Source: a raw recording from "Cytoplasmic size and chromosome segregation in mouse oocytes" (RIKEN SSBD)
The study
The authors artificially halve or double the cytoplasm of mouse oocytes, film them and controls through meiosis I, and ask whether cytoplasmic size affects the spindle and the chromosomes.

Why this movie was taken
It is one of a collection of recordings of single live oocytes, made to compare cytoplasmic sizes. Whether this oocyte was halved, doubled or a control was not recorded, nor was its stage at the first frame. Left panel: confocal fluorescence, maximum projection of 11 planes 4 µm apart; green (EGFP channel) is probably spindle microtubules and magenta (mCherry channel) probably chromosomes, both inferred because the archive names no markers. Right panel: transmitted light, middle plane only. 162 frames, about 5.17 min apart, 0 to 832 min; field 53 µm, 0.119 µm per pixel. 33 frames are missing and black. Jumps of the whole field are probably re-centring on the chromosomes. Images are smoothed, gamma 0.8, with one fixed contrast per channel, so a weak channel may show mostly background; bleaching is uncorrected. Depth is lost in the projection, and the field may not hold the whole cell. Nobody chose this recording for what it shows.

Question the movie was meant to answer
How do the two fluorescent signals and the cell change over time in an oocyte of a given cytoplasmic size?

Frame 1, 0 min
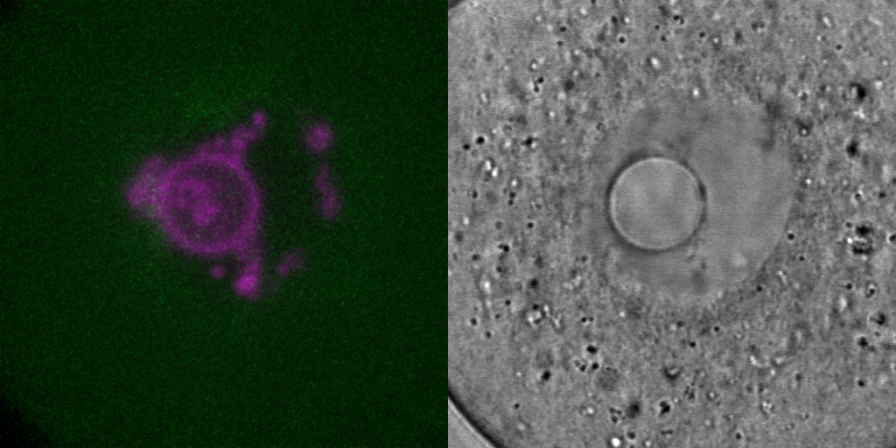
This is a mouse oocyte still in prophase I, with its germinal vesicle (GV) apparently intact. The large, clear nucleus, about 23 µm across, keeps out the granular cytoplasm and holds one smooth nucleolus about 11 µm wide. Chromatin, the probable mCherry target, rings the nucleolus and forms clumps elsewhere in the nucleus. This surrounded-nucleolus arrangement is typical of fully grown, transcriptionally silent oocytes able to mature; the discrete clumps may be bivalents already condensing, so breakdown could be near.

In such oocytes, rising CDK1 activity dissolves the nuclear envelope and nucleolus, releasing the chromosomes into the cytoplasm. With no centrioles, microtubules grow from acentriolar organizing centres and around chromatin, then sort into a bipolar spindle. Bivalents align over hours, the spindle moves to the cortex, and homologs separate as a small polar body is extruded. Cytoplasmic volume could alter this by changing the supply of spindle components or diluting nuclear factors and checkpoint signals.

No spindle exists yet: the EGFP probe is faint and diffuse in the cytoplasm and dimmer within the nucleus, as expected if it marks microtubules or their subunits outside an intact envelope. A slight enrichment beside the leftmost chromatin clump might be an organizing centre. The cell extends beyond the field, so its size class cannot be judged.

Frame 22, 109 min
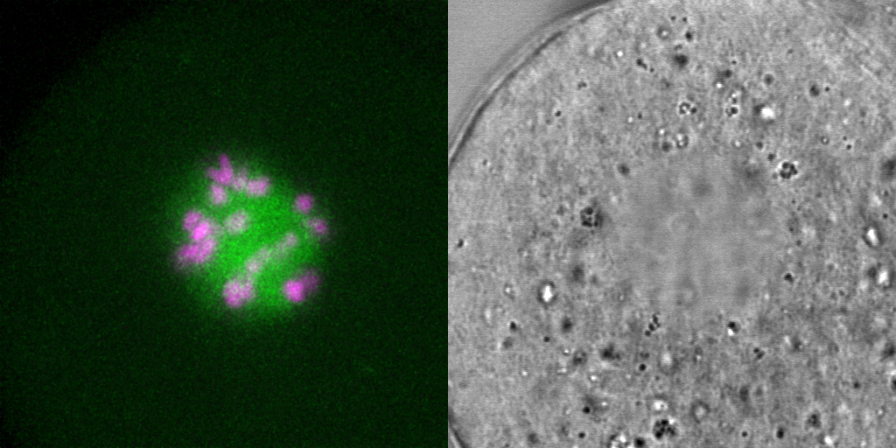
The oocyte has resumed meiosis and begun building its spindle from inside the former nucleus. Its nucleolus and clear nuclear region persist through 57 min, by which time faint EGFP patches form a ring around the nucleus, probably microtubule-organizing centres. Both nucleolus and nuclear outline are gone by 67 min, placing GV breakdown at about 57–67 min and supporting the earlier suspicion that it was near. Chromatin that ringed the nucleolus draws into a brighter, compact mass, while other bivalents stay in an arc around the shrinking nuclear space.

Microtubules invade almost at once: bright EGFP foci lie inside that space by 67 min, fill most of it by 72 min, and by 93 min the probe is far denser there than in the cytoplasm. Such enrichment favours polymer over simple mixing, probably nucleated by organizing centres and chromosome-generated Ran-GTP. Chromosomes then separate into discrete bodies, many lying around the edge of a roughly round, 18 µm microtubule mass at 109 min. In other mouse oocytes, outward microtubule forces produce this early prometaphase arrangement. No clear poles exist yet, and granules remain largely excluded from the region even without the nuclear boundary.

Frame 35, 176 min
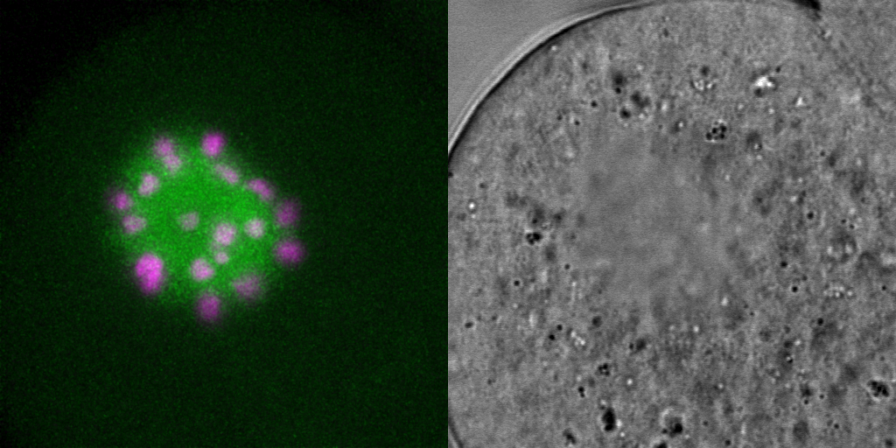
The oocyte is still in prometaphase I, about 1.8 to 2 h after GV breakdown, enlarging its microtubule mass and separating its bivalents without yet making two poles. Counting the chromosomes around it, the assembly grows from roughly 18 to 22 µm across. It becomes oval around 129 to 145 min but is much rounder again by 176 min, so that was not a lasting bipolar axis; tilting in the projection could also explain it.

The still apolar assembly is already nearing the cortex: the closest chromosomes lie about 18 µm from the cell edge at 109 min, 16 µm at 134–150 min and 12 µm at 176 min. Migration therefore appears to start before bipolarity, probably driven by cytoplasmic actin, although a change in cell shape would also shorten the distance.

Chromosome clusters and extended shapes resolve early, by about 155 min, into compact bodies. Some 18 are now distinguishable, close to the 20 bivalents expected. Many line the edge and others project over the middle, consistent with a shell around the microtubules. Continued polymer growth and outward pushing, perhaps by kinesins, probably spread them apart while condensation shortens them. No equatorial belt has formed, suggesting that stable, aligning kinetochore attachments are not yet established, as is usual this early in mouse oocytes.

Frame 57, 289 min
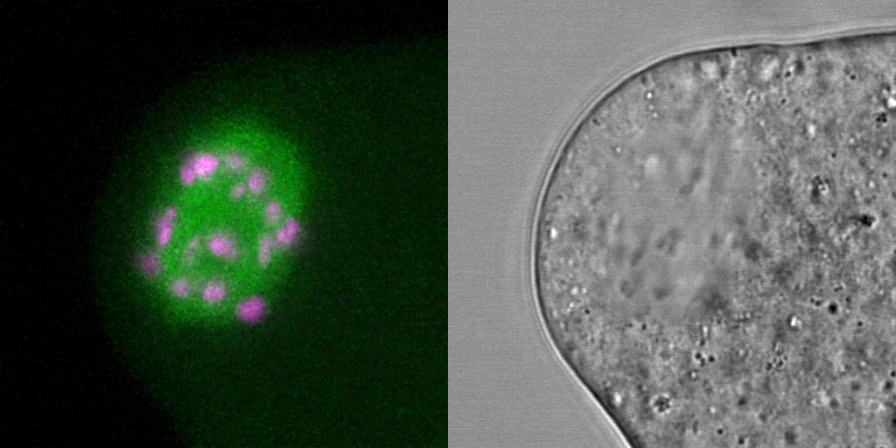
The oocyte's round microtubule mass is becoming an elongated, probably bipolar spindle. The EGFP probe first reaches beyond the chromosomes on opposite sides at about 233 min, roughly 3 h after GV breakdown, and clearly does so by 253 min. That axis persists to 289 min at about 25 µm long, unlike the earlier transient oval. In mouse oocytes, kinesin-5 slides antiparallel microtubules apart to turn a spherical spindle into a bipolar one (PMC12457643), and organizing centres probably gather into the two broad poles here.

Bivalents largely vacate the ends, but still form a ring rather than a plate. In transmitted light at 274–289 min most of them are sharp in a single focal plane, so they lie in a shallow layer; this suits a prometaphase belt seen obliquely or nearly face-on. Several lengthen, roughly along the spindle axis, which could reflect kinetochores pulling homologs toward opposite poles, though reorientation would look similar.

Most of the approach to the cortex comes before this elongation: the closest chromosomes go from about 12 µm to 7 µm from the cell edge by 212 min, then only to about 5–6 µm by 289 min. Because the cell also bulges there and the spindle lies side-on, reshaping may contribute as much as migration.

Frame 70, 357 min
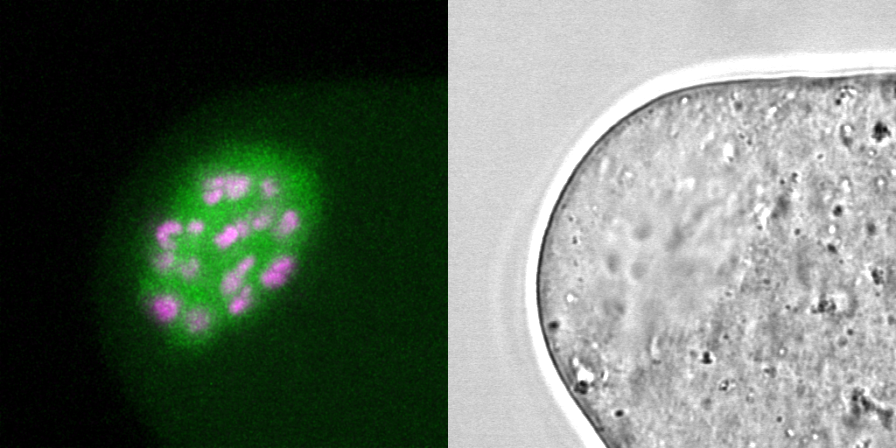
The oocyte's bivalents gather into a belt across a now convincingly bipolar spindle, then spread out again. From 289 to 326 min their r.m.s. spread along the spindle axis falls from about 5.5 to 3.6 µm as the spindle reaches about 27 µm, leaving two broad, chromosome-poor ends. At 320 min several bivalents are stretched to about 4 µm and parallel to the axis. This shared orientation strengthens the earlier idea that kinetochores are pulling homologs toward opposite poles.

The belt does not last in view. At 336 min one bivalent lies outside the spindle's side and another near a pole, and by 357 min the spread is back to about 5.5 µm, though some bivalents remain stretched along the axis. Incorrect attachments being released and remade probably keep some moving, as in other mouse oocytes 4–5 h after GV breakdown. A turning spindle could also spread a belt in projection: few bivalents are sharp in the transmitted-light plane at 305–346 min, as for a belt stacked in depth, and more are sharp at 357 min. True loss of alignment is therefore uncertain.

The spindle stays about 24–27 µm long and side-on to the cortex, without clear further approach. No homologs have visibly separated.

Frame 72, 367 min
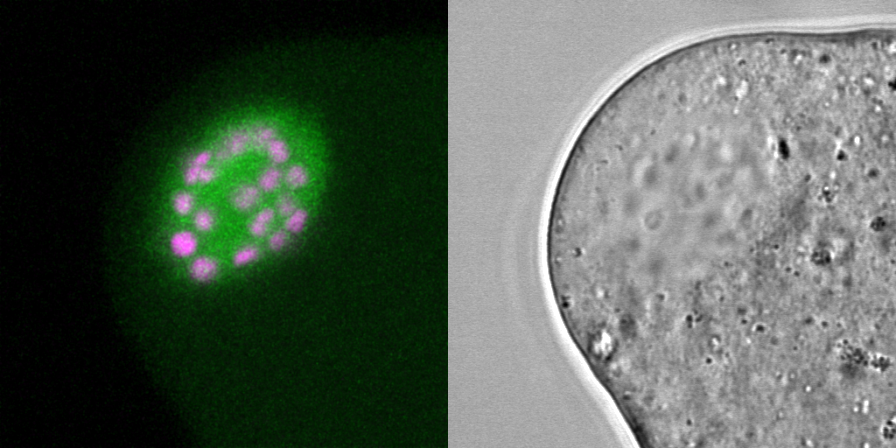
The spindle is probably tipping toward the viewing direction, so its bivalents are now seen more nearly along its axis. Within 10 min most of the bivalents that were stretched parallel to that axis look short and round, and many of them now trace an oval around a microtubule-rich interior, with several still projecting inside it. The EGFP-labelled spindle shortens from about 26 to 23 µm without narrowing. A prometaphase belt, in which bivalents encircle the spindle surface, would look like this when viewed obliquely from one end. Almost half of the bivalents are also sharp in the single transmitted-light plane, more than at 305–346 min, so they now lie in a shallower layer.

This favours tilt as a large part of the spread at 357 min, but not all of it. The oval is longer along the spindle's outline than across it, about 20 by 16 µm, and simple tipping of a round belt cannot produce that; the belt would have to be flattened, or some bivalents truly displaced. Lost kinetochore tension, letting bivalents recoil while the spindle shortened, also remains possible. The projection cannot settle it.

About 18 bodies remain distinguishable, with no sign of homologs separating or of the spindle moving closer to the cortex.

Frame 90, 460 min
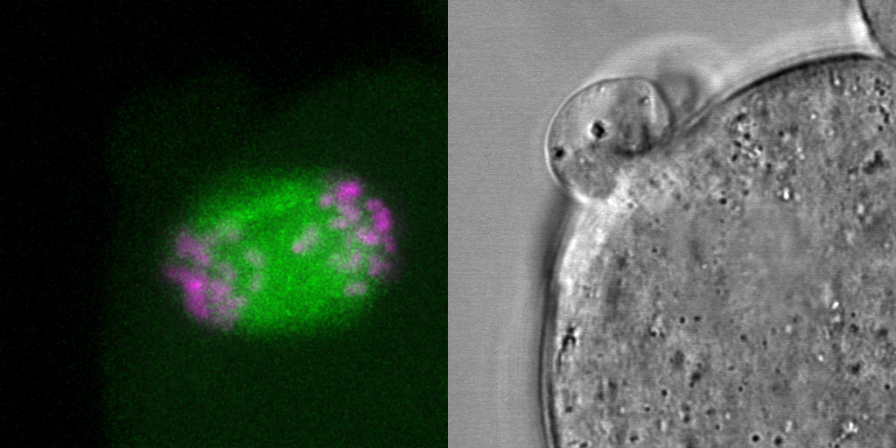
The oocyte has entered anaphase I, and homologs begin to part between 444 and 450 min, about 6.3–6.6 h after GV breakdown. Through 444 min roughly 20 bodies are distinguishable; at 450 min about 29 smaller, dimmer ones are, still spread over the spindle. This fits bivalents splitting into homologs before clear groups have formed. By 460 min two groups lie at opposite spindle ends, about 18 µm apart, with EGFP-dense microtubules between them. The checkpoint has presumably been satisfied or overridden, letting the APC/C activate separase, which cuts cohesin along the arms. A body inside one group may be lagging.

No edge-on plate is seen beforehand. The ring-like outline at 367 min recurs at 388–403 min, then its interior fills, and over half of the bivalents are sharp in one transmitted-light plane at 398–434 min. A belt or plate viewed nearly face-on would look like this, so scattering in projection is weak evidence for misalignment, although the long spindle outline keeps the view uncertain. Mouse oocytes can enter anaphase with a few misaligned bivalents (PMC3898714).

Between 450 and 460 min the spindle axis swings by roughly 40°, the cell outline rounds up, and the cortex bulges out beside the spindle with faint EGFP inside. Falling CDK1 activity probably released actomyosin contraction. Both chromosome groups appear to remain in the main cell, so this may be a bleb or an early, misplaced polar body, not a completed one.

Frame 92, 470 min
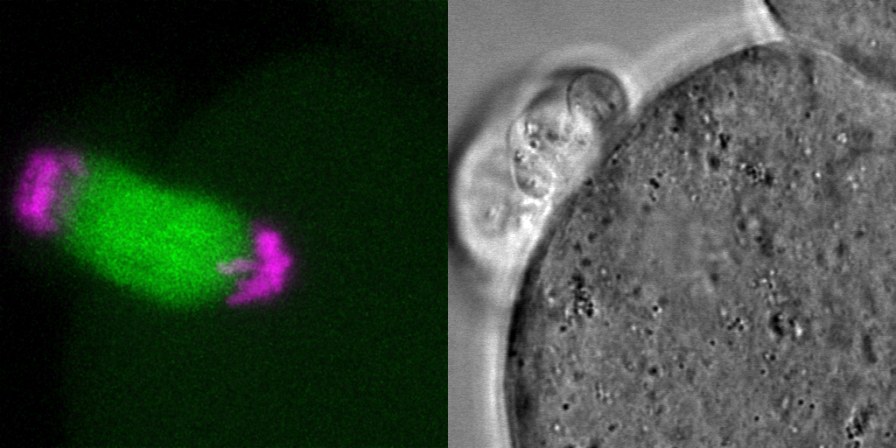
The oocyte is in late anaphase I and is pushing one homolog set out into a forming first polar body. Between 460 and 470 min the chromosome groups move from about 18 to 28 µm apart, close to 1 µm per minute, and each draws from scattered bodies into a compact plate. The EGFP-dense spindle does not visibly lengthen, staying about 24 µm long while it narrows from roughly 15.5 to 11.5 µm. The chromosomes thus travel to its ends and just past them, which fits shortening kinetochore fibres. Midzone sliding may add to this, since microtubules near the poles could be lost as fast as the centre extends, and tilt affects both lengths.

The lagging body suggested earlier catches up with the set remaining in the oocyte and now joins it as a short projection.

The spindle turns further, by roughly 35–40°, pointing one end outward. Beside the earlier protrusion, the cortex raises a new bulge at 465 min, and by 470 min the outer chromosome group overlies it, beyond the main cell's outline. The earlier protrusion shrinks into smaller rounded pieces, so it was probably a bleb. Chromatin-driven actomyosin remodelling probably shapes the new bulge. The spindle still spans its base without a waist.

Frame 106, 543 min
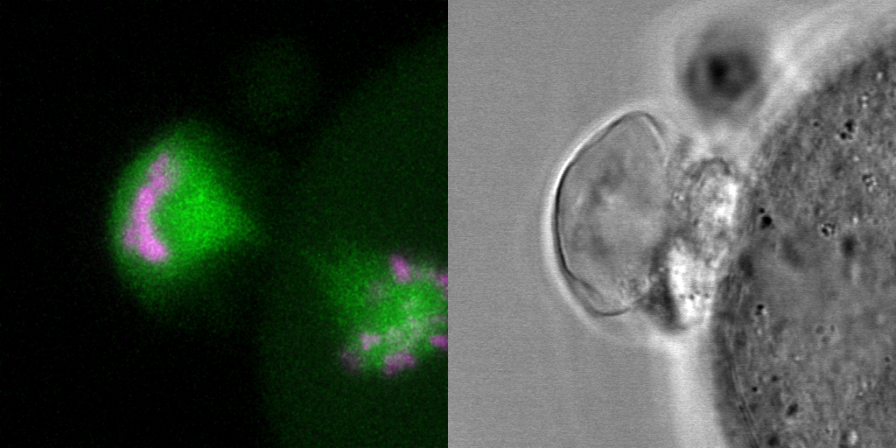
The oocyte has pinched off its first polar body and is starting to build a meiosis II spindle without an interphase nucleus appearing. A furrow already squeezes the EGFP-labelled midzone into an hourglass at 475 min, with a waist of about 6.5 µm, presumably through an actomyosin ring. The chromosome sets stay about 28–29 µm apart until 506 min while the waist narrows to 4 µm, so constriction continues after separation has paused. The waist is a thread under 2 µm wide by 532 min, with the sets about 34 µm apart, and no microtubule bridge is visible at 543 min. Membrane abscission itself cannot be confirmed.

The two sets now behave differently. The polar body's stays a curved plate, while the oocyte's loosens by 532 min and is scattered around a new microtubule mass by 543 min. These bodies are probably sister-chromatid pairs held at their centromeres by protected cohesin, with rebounding CDK1 activity driving the new assembly.

The polar body has rounded up, and a small, faintly EGFP-positive sphere lies apart from it, supporting the earlier bleb reading.

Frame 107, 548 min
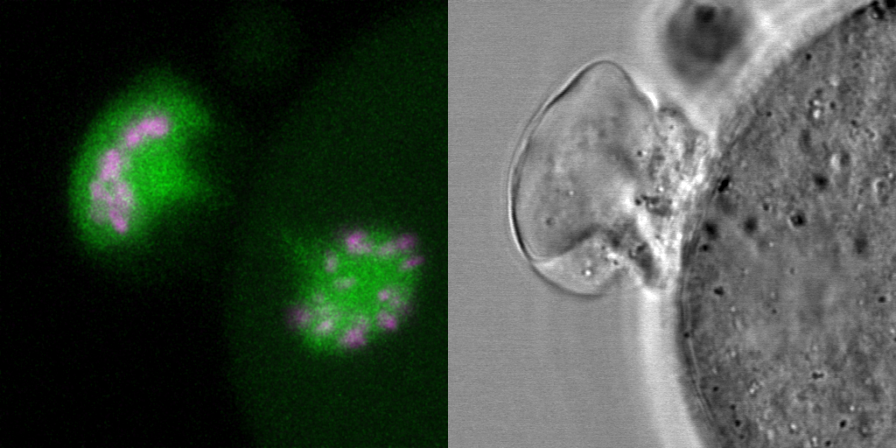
The polar body's chromosomes are now loosening too, so my contrast between a loosening oocyte set and an intact polar-body plate reflected timing more than fate. Within 5 min the curved plate opens a gap, and its lower part becomes a loose cluster of bodies. This probably reflects loss of the compaction that held the anaphase set together, perhaps as microtubules reorganise around it. A plate turning in depth could exaggerate the change.

In the oocyte, chromosomes surround a roughly round, 14 µm microtubule mass with no clear poles, resembling the shell seen early in meiosis I but smaller. About a dozen bodies are distinguishable; overlap probably hides others. A faint EGFP tail still points toward the polar body, probably a midzone remnant, without visibly connecting the cells.

The polar body becomes lobed and indented rather than remaining rounded, suggesting its actomyosin cortex is still contracting unevenly or being pulled where it touches the oocyte.

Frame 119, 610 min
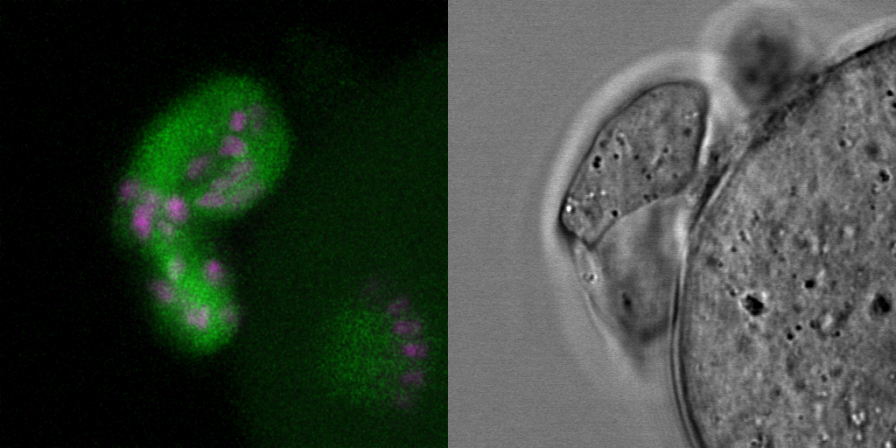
The polar body's cortex is still actively contracting, and it is carrying a loosened chromosome set with it. Deep folds cross its free side at 558 min, away from the oocyte, favouring its own actomyosin over tugging at the contact. It becomes angular by 579 min, then stretches into a bent, two-lobed body about 35 µm long by 610 min. Chromosomes occupy both lobes and cluster at the waist, so the EGFP-rich cytoplasm has organised no obvious bipolar spindle to hold them. The waist could precede fragmentation, but no separation is visible. No zona is evident to restrain the polar body; it may have been removed.

The oocyte's microtubule mass widens from 14 to about 18 µm by 589 min and becomes more diffuse, with chromosomes still scattered and no stable poles. At 599–610 min a row of chromosomes lies beside dimmer EGFP. This could be rearrangement, but simultaneous fading suggests part has left the imaged depth, so I would not call it a metaphase II plate.

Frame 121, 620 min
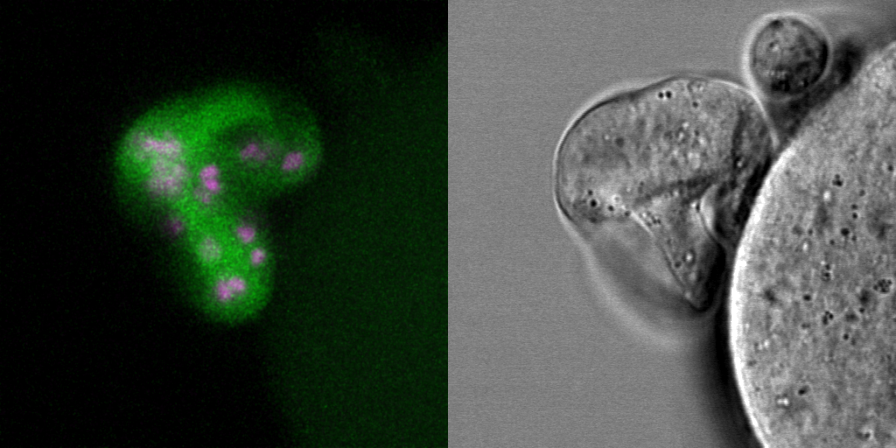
The polar body keeps remodelling its cortex but does not fragment. The two lobes remain joined by EGFP-rich cytoplasm, and the link between them looks broader, so the waist I flagged at 610 min has not become a cut. By 620 min the sharp corner on its free side has become a smooth, rounded shoulder, while the upper lobe reaches toward the oocyte. Local relaxation alongside continued actomyosin contraction probably drives this, although a changed focal plane exaggerates the difference.

The EGFP probe is not spread evenly through this cytoplasm. It is dense at the shoulder, through the link and in the lower lobe, but about a quarter as bright in part of the upper lobe that transmitted light shows full of granular cytoplasm. That patterning suggests microtubule polymer along one side of the cell rather than a simple volume fill.

The polar body's chromosomes lie mostly along this dense band without aligning. Fewer are in the upper lobe's far end, and many now cluster at the shoulder. Some bodies look double, possibly sister chromatids or merely neighbours. No bipolar spindle is evident to hold them.

The oocyte's microtubules and chromosomes fade together and vanish by 620 min, as the small sphere comes into focus. That supports departure from the imaged depth rather than spindle disassembly, so meiosis II progress cannot be judged here.

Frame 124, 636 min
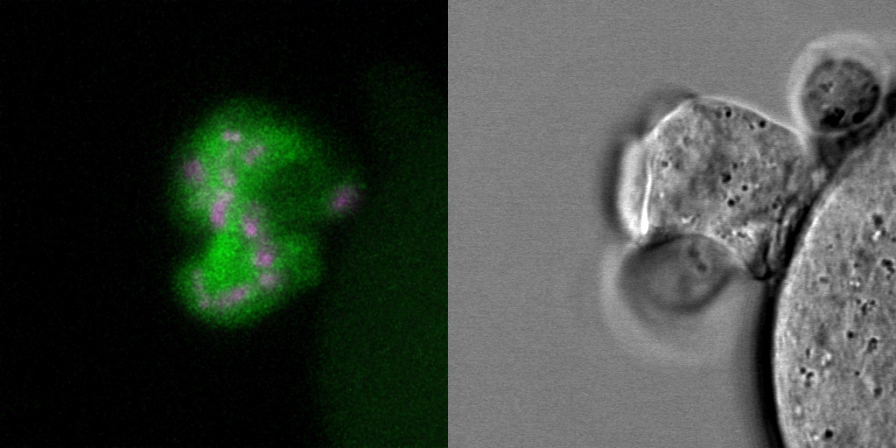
The polar body is shifting cytoplasm between its lobes, still without dividing. From 625 to 636 min the narrow lower lobe swells from about 10 to 18 µm across, while the shoulder on the free side draws in and a cleft forms between the two lobes. A crease also crosses the upper lobe's free face by 636 min. Uneven actomyosin contraction probably squeezes cytoplasm into a weaker region of cortex, although rolling of the body could contribute. The waist therefore returns after seeming to broaden at 620 min, so that relaxation was brief. EGFP and chromosomes still cross it, and no cut is visible.

The EGFP probe is densest in the waist and lower lobe, and several chromosomes now line that lobe's edge, while part of the granular upper lobe stays several times dimmer. This is probably microtubules gathering near the chromosomes: the projection keeps only the brightest plane, so thicker cytoplasm alone should not look this much brighter. No separate poles are evident. One chromosome remains isolated in the tip facing the oocyte.

The oocyte shows only diffuse EGFP; its own chromosomes have not reappeared.

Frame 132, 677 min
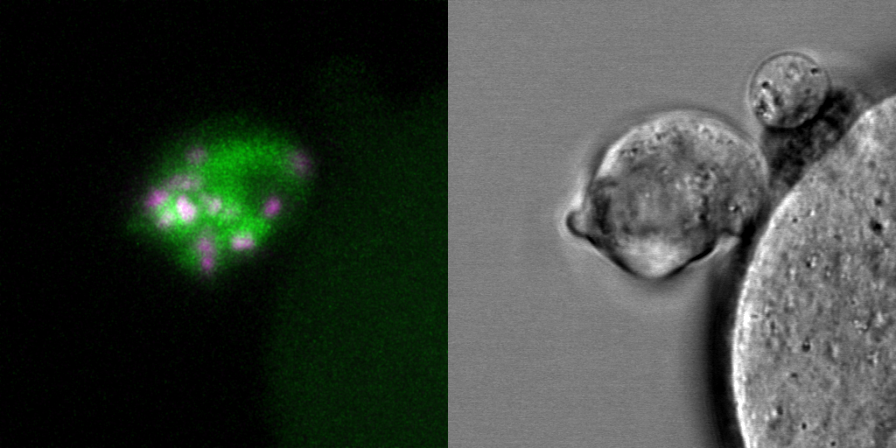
The polar body is gathering its two lobes back into one compact cell, so the waist that returned by 636 min again leads to no cut. The lower lobe flattens against the upper one by 641 min and the cleft is largely lost by 661 min. The EGFP-positive body then shortens from about 26 to 22 µm and changes little from 672 to 677 min. Cortical actomyosin probably relaxes at the waist while tension elsewhere pushes cytoplasm back through it. However, the overlapping outlines at 651–677 min suggest the lobe also swings above or below the other, which would exaggerate the merger. A small knob on the free side from 661 min may be a leftover fold or a bleb.

Inside it the EGFP probe becomes more concentrated and more structured. From 651 min a bright focus near the free side sends two arms around a dimmer, granular interior, and the chromosomes crowd around that focus, with a few still near the oocyte. This is probably a growing microtubule array, bent and without a plate, so the dense EGFP in the lower lobe at 636 min may have been an early part of it. Folding of the cell could also bend and stack existing microtubules.

The oocyte's chromosomes remain out of view.

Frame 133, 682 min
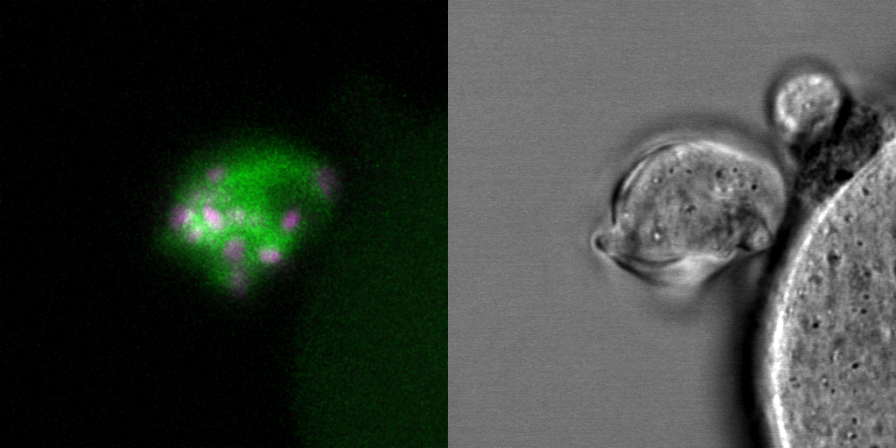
The polar body has nearly stopped reshaping, and its two lobes now look folded against each other rather than truly merged. Its chromosomes keep almost the same relative arrangement over these 5 min, and the EGFP-filled body keeps its size and outline, so little cytoplasm is flowing. The set remains scattered, with no poles or plate.

The new edges in transmitted light mostly come from a different focal plane, since the small sphere blurs as the polar body's granules sharpen. In this plane, a sharp granular dome lies beside a blurred lower part, separated by a curved fold, and a small rounded pocket sits behind a notch near the oocyte. This strengthens my earlier caution that one lobe had swung above or below the other, so the regathering at 677 min was probably overstated. A continuous but creased cortex would look similar, and no cut is visible.

The oocyte's own chromosomes remain out of view.

